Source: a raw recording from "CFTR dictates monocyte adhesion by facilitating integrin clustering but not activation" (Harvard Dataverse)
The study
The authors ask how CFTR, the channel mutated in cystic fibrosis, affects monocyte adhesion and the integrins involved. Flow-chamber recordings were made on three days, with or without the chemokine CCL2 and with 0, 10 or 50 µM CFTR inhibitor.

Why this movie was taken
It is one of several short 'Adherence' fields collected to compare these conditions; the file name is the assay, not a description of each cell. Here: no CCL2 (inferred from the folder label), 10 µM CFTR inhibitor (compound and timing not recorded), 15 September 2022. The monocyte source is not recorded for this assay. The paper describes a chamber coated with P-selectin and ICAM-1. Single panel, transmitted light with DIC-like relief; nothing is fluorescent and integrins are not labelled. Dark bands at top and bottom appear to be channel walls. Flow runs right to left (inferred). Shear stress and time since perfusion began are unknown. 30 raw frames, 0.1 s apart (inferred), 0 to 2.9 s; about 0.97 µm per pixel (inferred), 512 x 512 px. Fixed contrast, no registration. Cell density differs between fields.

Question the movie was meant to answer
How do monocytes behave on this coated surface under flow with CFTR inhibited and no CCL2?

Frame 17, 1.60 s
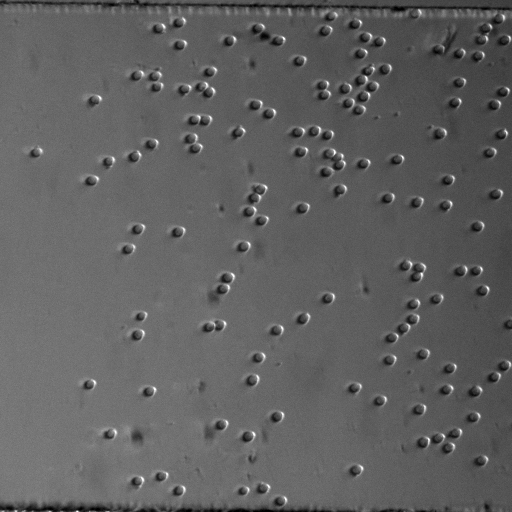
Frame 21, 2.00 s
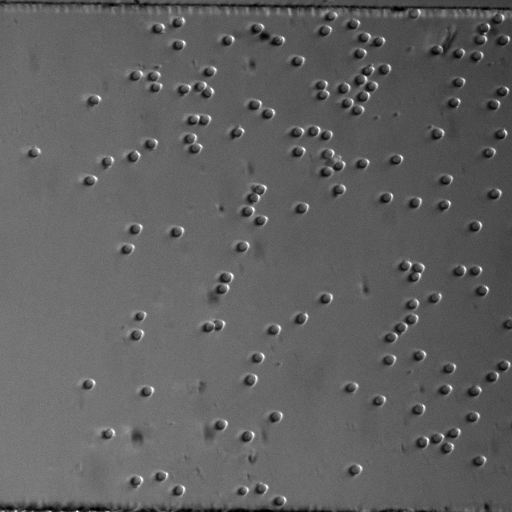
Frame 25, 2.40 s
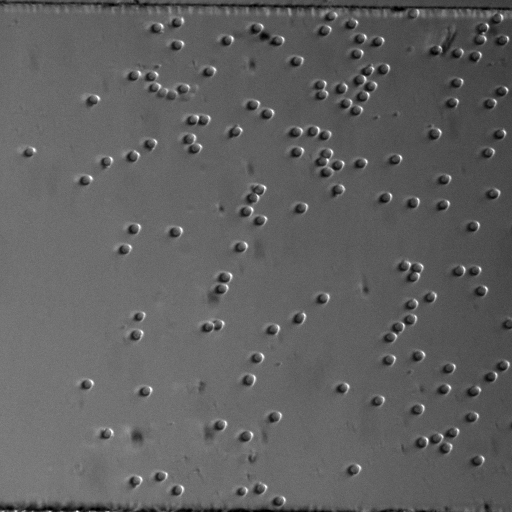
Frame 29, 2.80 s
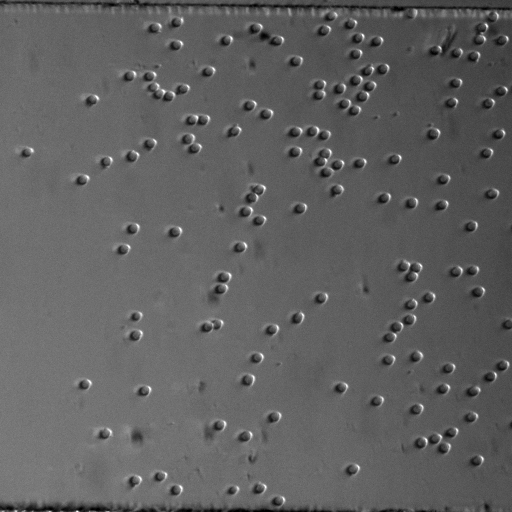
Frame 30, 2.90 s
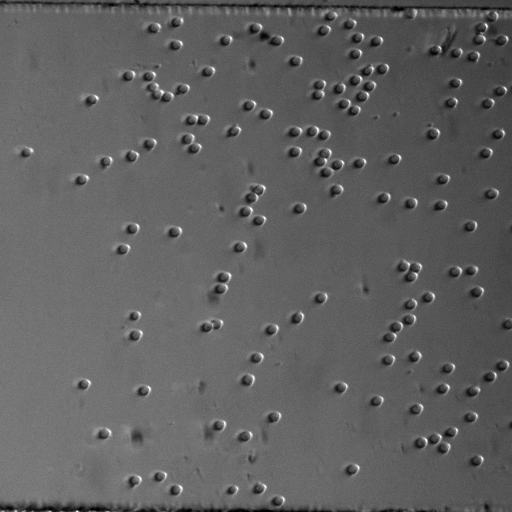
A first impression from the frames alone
Two touching monocytes let go almost together, skip about 35 µm and are caught again at a group of cells. Seen: one trio member fades at 2.3 s. By 2.4 s two are missing and two faded cells lie about 35 µm downstream. By 2.5 s both are sharp and creeping at 7-8 µm/s, while the third member of the trio hardly moved. Known: P-selectin–PSGL-1 bonds form fast enough to catch a skipping cell. Inference: near-simultaneous release suggests mechanical coupling, with one cell dislodging the other or the pair sharing load-bearing bonds. Recapture after such a fast skip suggests an intact selectin system or help from the cells ahead. The jump is several times longer than the other slips, so it may be brief full detachment rather than ordinary bond turnover.

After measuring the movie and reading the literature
Touching monocytes slip together, then lodge downstream
In one event, two touching monocytes on a sticky surface under flow let go within about a tenth of a second, paused beside a neighbouring cell and came to rest about 27-45 µm downstream against another cell; whether one dislodged the other is not shown.

First, what came out against the coupling claim: in this movie joint release of touching cells happened once, against 0.17 expected by time-shuffling (P=0.17). The tests that would settle the cause, fast imaging of release delays and receptor blockade, cannot be run on these data. Mechanism is therefore inference.

The event itself is real (1 event, 2 cells). At upper left three monocytes crept in a row. The rearmost, C, moved nearly twice as fast as B and slid against it in frames 13-15, while front cell A had almost stalled. In frame 24 C lost about a quarter of its contrast, B under a tenth. In frame 25 neither remained at its original site, and two cells stood downstream at about 60% contrast, becoming full in frame 26. This is what camera exposure averaging does to a cell that arrives part-way through a frame: averaging causes the fading, but cannot produce the displacement, which persists sharply for five frames. These are unprojected raw frames without duplicates or splices. The 3 s excerpt does limit the count.

The first reader missed two faint intermediate images in frame 25, at 21-27% contrast and one cell diameter from A. So the pair did not make one clean leap: it paused beside A and then ran on until it touched the next cell, D. Spacing was about 10 px before and after. This makes newcomers from the stream very unlikely.

I favour contact coupling: C leaned on B and its loss of hold took B along. C fading first and the kept spacing fit, as would a genuine adherent doublet. Coincidence remains possible. By eye, joint slips of touching cells recur in 2 of 5 other movies, with 50 µM inhibitor and with CCL2 and no inhibitor. Counting independent episodes over five movies, touching pairs gave 8 against 3.3 expected (P=0.015) and separated pairs 6 against 4.7 (P=0.32), but half of the eight are in one field, and overlapping cells can cause false detections. Nothing ties this to CFTR inhibition.

Full detachment is undecided: exposure, dead time and shear are unknown, and thin tethers are invisible. Recapture does not demonstrate an intact selectin system; neighbouring cells lie where the pair paused and ended, and the creep afterwards, about 9 µm/s, only suggests renewed bonds.

Nearest paper opened is PMC4928115, in which single neutrophils on P-selectin jump when tethers break. Left as new is the paired jump of touching monocytes with a pause beside a third. I found no report of that, but the search was limited and the source paper could not be opened. I rate it a new case of a known kind.

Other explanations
(1) Coincidental independent tether breaks: about 15%. Not excluded statistically here (P=0.17); the near-equal arrival and kept spacing argue against it. (2) Knocked by an unseen free cell or brief local flow disturbance: about 12%. No incoming streak was seen in frames 23-25 and neighbours did not jump; a blurred cell could be missed. (3) Newcomers captured while B and C washed away: about 3%. Intermediate ghosts, matching loss and gain and kept spacing argue against it. (4) Imaging artefact: under 2%. (5) A true adherent doublet (for example L-selectin/PSGL-1) rather than pushing: a variant inside the best explanation, not separable here. Full detachment versus residual tethers: undecided. If the exposure fills the 0.1 s frame, mean speed over the jump is about 430-710 µm/s including the pause, slower than free streaks of 110-140 px; the final leg, if it took the unaccounted 0.14 exposure, would exceed 1,000 µm/s. Exposure and dead time are unknown.

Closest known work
PMC4928115 (opened, passages read), nearest: single neutrophils rolling on P-selectin jump forward when a tether breaks, with a very large jump when several break within about 0.5 s. Same: sudden slip, continued rolling. Differs: single cells, side view. What is left as new: two touching monocytes jumping together with a pause beside a third. PMC8230032 (opened, passages read): tether-break jumps about 2 µm; ours is over ten times longer. PMC3281875 (opened, passages read): an adherent leukocyte changes local flow, drag on touching spheres is reduced, and tumour cells are captured on its downstream side; our pair stopped on the upstream side of D. PMC13685610 (opened, passages read): same group's sister study; no paired slip in the passages read.

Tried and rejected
Measurements against the reading: joint release not above chance in main (P=0.17), 10 µM field 5 (P=0.36), CCL2 field 5 (P=0.38), untreated field 5 (0 episodes, P=1) or 10 µM field 3 (P=0.10); only 50 µM field 4 (4 vs 1.2, P=0.01). My first pairwise count (12 vs 3.1) overstated independence and is replaced by episodes. The automatic test missed the visible CCL2 event, so its sensitivity is limited. 'Exactly equal' arrival is withdrawn. A smear at the destination in a running-median view of frame 24 was absent with only earlier frames as reference: median artefact. Not runnable here: release delays at high frame rate, L-selectin or PSGL-1 blockade, shear stress. No link to CFTR inhibition is claimed.

